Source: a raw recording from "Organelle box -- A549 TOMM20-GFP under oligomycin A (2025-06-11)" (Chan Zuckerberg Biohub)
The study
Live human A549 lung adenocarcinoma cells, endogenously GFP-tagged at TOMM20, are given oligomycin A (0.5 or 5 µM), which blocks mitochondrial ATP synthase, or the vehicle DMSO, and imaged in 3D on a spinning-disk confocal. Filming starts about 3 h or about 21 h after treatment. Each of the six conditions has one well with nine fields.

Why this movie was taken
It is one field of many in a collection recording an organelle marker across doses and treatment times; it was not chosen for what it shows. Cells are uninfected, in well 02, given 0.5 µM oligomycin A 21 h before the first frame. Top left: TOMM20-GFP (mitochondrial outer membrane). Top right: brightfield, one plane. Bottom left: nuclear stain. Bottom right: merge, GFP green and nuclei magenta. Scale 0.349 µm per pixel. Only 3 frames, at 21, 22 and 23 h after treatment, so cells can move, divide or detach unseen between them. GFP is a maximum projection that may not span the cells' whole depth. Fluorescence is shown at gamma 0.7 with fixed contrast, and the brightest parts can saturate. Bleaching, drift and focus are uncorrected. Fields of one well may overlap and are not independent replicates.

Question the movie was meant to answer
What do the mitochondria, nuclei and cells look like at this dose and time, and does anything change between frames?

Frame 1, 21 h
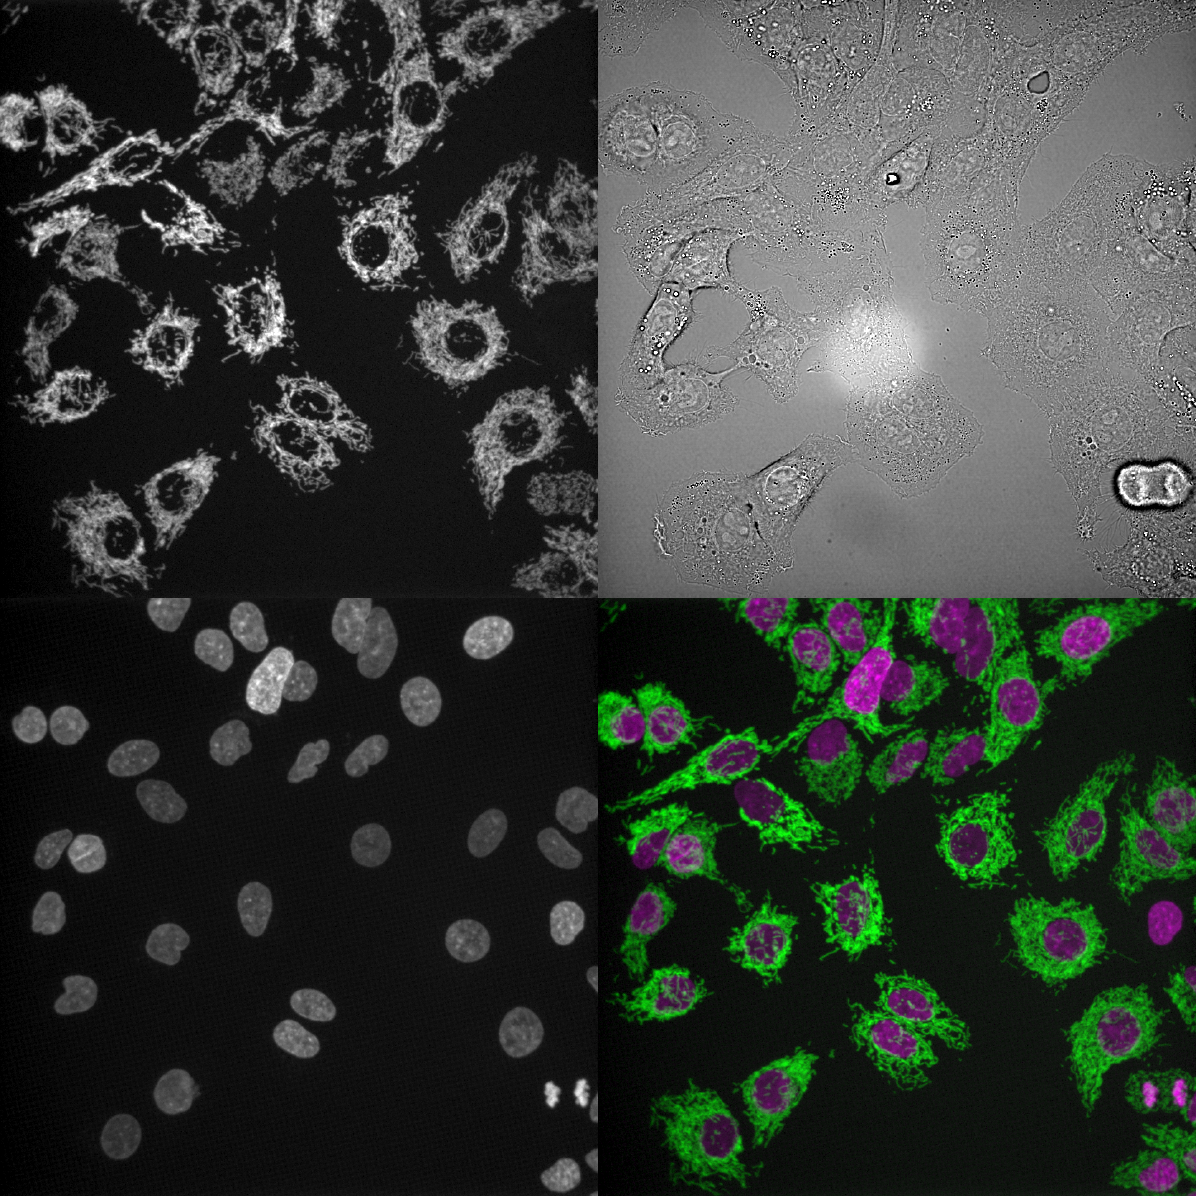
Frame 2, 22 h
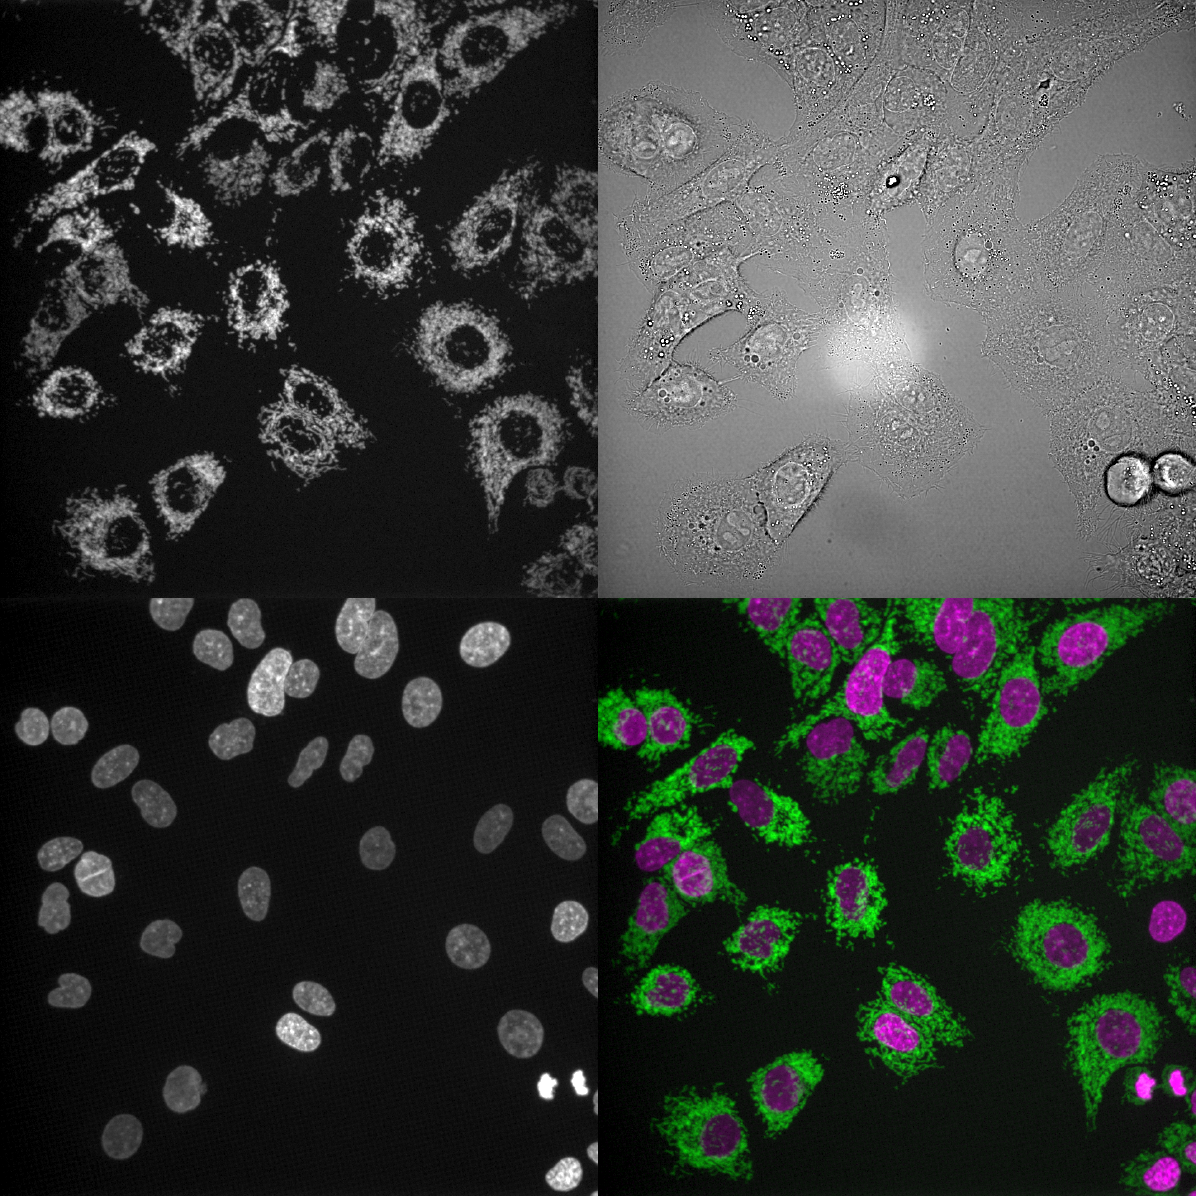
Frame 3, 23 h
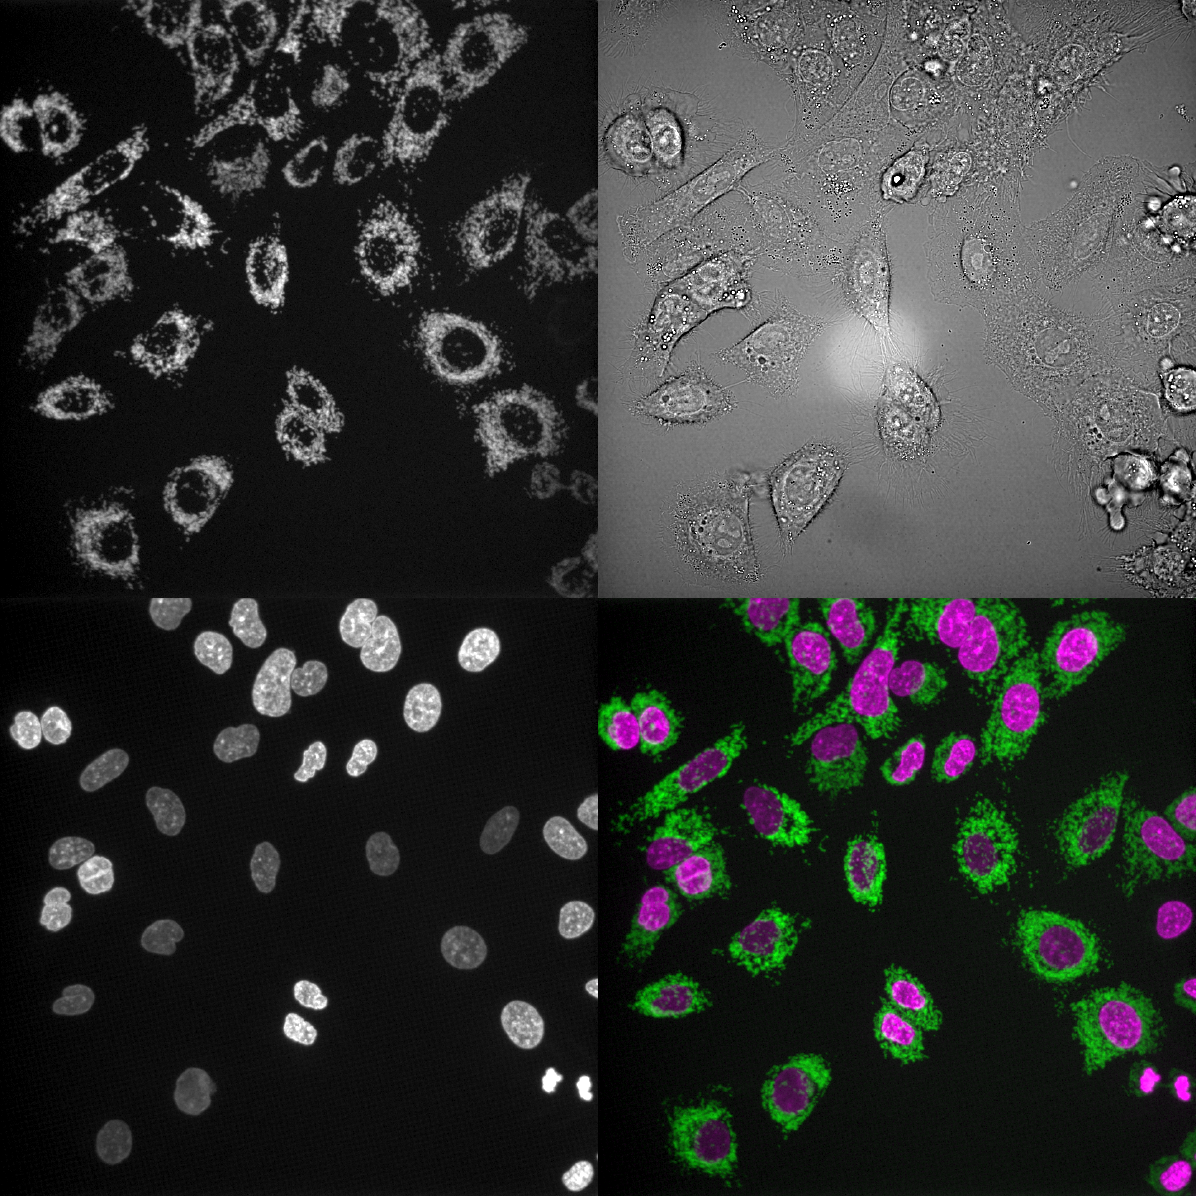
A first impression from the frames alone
Mitochondrial fragmentation and nuclear brightening come apart between cells. Frames: by 22 h the TOMM20 threads have become rods and dots in nearly every cell, including isolated cells left of centre and at lower left. Many of those isolated cells keep dim, smooth nuclei at 23 h, while most nuclei in the upper right cluster and both in the central pair brighten. Inference: fragmentation is a field-wide response that does not by itself set off the nuclear change. A second, cell-specific threshold, such as dye efflux, glycolytic reserve, cell-cycle stage or crowding, may decide which cells go further. This is sharper than the single ordered decline described in the notes.

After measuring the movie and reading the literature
Mitochondria shorten widely; only some nuclei then brighten
In one filmed field of drug-treated lung-cancer cells, mitochondria shortened within an hour in 24 of 25 cells, yet an hour later only 14 of the 25 nuclei had taken on much more stain; one of two drug-free fields shows a similar split, so the cause is not settled.

The test the strong claim needs came out against it. To say that a cell's fragmentation does not predict its nuclear brightening, the degree of fragmentation must be measurable per cell. Scored in the two halves of each cell, it is not: the halves do not agree (split-half rho about zero in main). I withdraw that claim; the near-zero correlations cannot decide it.

The simpler observation stands. In the main field mitochondria are threaded at 21 h and shorter in 24 of 25 tracked cells at 22 h. Nuclear dye had risen more than 1.5-fold in 1 of 25 by then and in 14 of 25 by 23 h. All 11 dim cells had shortened mitochondria. So shortening does not by itself bring on brightening within the hour. Whether dim cells would follow later is unknown, as filming stops. The reverse case, dye doubling in a cell that still looks threaded, is one cell by eye, and the score counts even that cell as shortened. Projection, rounding and focus could alter brightness, since nuclear thickness is unseen and sharpness falls at 23 h. They do not readily explain over two-fold rises beside flat nuclei with little change in area, and eroded nuclear cores give the same 14 of 25.

The cause is untested. The split recurs in three other oligomycin fields and in one of two vehicle fields: at 3 h, 21 of 30 cells shortened and 15 of 30 brightened. This and the change during filming suggest stress from imaging or handling. Against that, the time-matched vehicle field is nearly quiet (10 and 1 of 19), and both changes are commoner across oligomycin fields (100/118 v 31/49; 72/118 v 16/49). With one well per condition and no unfilmed control I give imaging stress about 0.45 and drug about 0.4.

Brightening goes with contraction and rougher brightfield texture, so it marks deteriorating cells. Nuclei within 17 µm brighten alike (36 pairs in five fields, p=0.001), though singly the 5 µM field is not significant and main has three pairs. Ancestry and local surroundings are not separated. Crowding matters in main only, and no threshold is shown. Lost dye efflux, known to vary in A549 (PMC5113006), is possible but untested.

The nearest opened paper, PMC10329692, shows fragmentation and nuclear condensation as recoverable stress steps. What remains new is small: counts in these cells and the likeness of neighbours.

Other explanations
1. Oligomycin energy stress as main driver, with cell-specific glycolytic reserve (about 0.4). For: time-matched contrast and pooled counts above. Against: vehicle 3 h, the spread within one well (9/30 to 23/29), change only during filming. One well per condition, so well or field effects are confounded with drug.
2. Dim cells only lag (about 0.5; compatible with either cause). For: 1/25 bright at 22 h, 14/25 at 23 h; early rise goes with total rise in other2, other3, other5 and other7 (rho 0.49-0.63), though the two share the first-frame value. Against: main and other6 show no such link (0.19, 0.13), and several dim main cells are flat. Filming stops, so untested.
3. Falling dye efflux lets dye in (about 0.3 as brightening mechanism). For: integrated signal rises; A549 varies in Hoechst efflux (PMC5113006). Against: no inhibitor, dye not named, starting dye inconsistent (pooled rho 0.07, p=0.39).
4. Maximum projection, rounding or focus makes the brightening (about 0.1 as sole cause). For: cells contract, sharpness falls at 23 h, and thickness is unseen. Against: over 2-fold rises with little area change (cells 7, 9, 29) beside flat nuclei in the same frame.
5. Degree of fragmentation does predict brightening but the score cannot see it (about 0.4, raised after). Vehicle 3 h hints at it (length change rho -0.40, CI -0.72 to -0.01).

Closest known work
Nearest opened: PMC10329692 (passages). Stressed SH-SY5Y and other lines show shrinkage, mitochondrial fragmentation and nuclear condensation, recoverable before cytochrome c release. Same: both are stress steps, neither in itself commitment to death. Differs: other stressors; the passages read do not compare the two cell by cell. Left as new: only the counts in A549 TOMM20-GFP cells and the likeness of close neighbours.
PMC11853634 (opened, passages): laser exposure changes mitochondrial shape, including on spinning disk; differs in form (pearls), red dyes, Drp1-knockdown fibroblasts.
PMC3260148 (opened, passages): single-cell mitochondrial morphology in MCF-7; calls the relation to apoptosis signalling unresolved and apparently paradoxical; other drugs.
PMC5113006 (opened, passages): A549 cells differ in Hoechst efflux through ABCG2; flow cytometry, no mitochondria.
PMC11468280 (opened, passages): Hoechst concentration and excitation as hazards in live imaging; at its own optimised exposure it found no light effect on proliferation, so it supports a dye hazard more than a light one.
Not opened, abstract openings only: PMC5785974, PMC6428895 and PMC6303304, PMC6851089.

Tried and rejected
Claim withdrawn: 'degree of fragmentation does not predict brightening'. Correlations were near zero in main and pooled within movies (length -0.10, p=0.25; end points 0.06, p=0.50), but the score's split-half agreement is about zero.
Claim narrowed: 'brightening can precede fragmentation'. By score 7 of 17 early-bright cells over five fields were not shortened (0/1 main, 0/1, 3/6, 1/4, 3/5), with this unreliable score; by eye, one main-field cell.
Raw pooling of four oligomycin fields showed more length loss in dim cells; it mixes fields with different rates and is not used.
Nuclear size (main rho -0.37, p=0.051; pooled -0.11, p=0.18), starting dye and crowding: not consistent. Two distinct groups: in main BIC 40.7 v 42.0, so no threshold shown.
Neighbour likeness field by field: p=0.003 (3 pairs, main), 0.038, 0.005, 0.066 (5 µM, not significant), 0.042; vehicle 21 h p=0.41. At 40-60 px pooled p=0.009, but four of the five fields singly p>0.05 except main p=0.049.
Footprint change at 22 h failed (NaN); brightfield change at 22 h weak (rho 0.14, p=0.10).
Not opened: oligomycin 3 h fields, second vehicle 21 h field, another 0.5 µM field (limit of five).

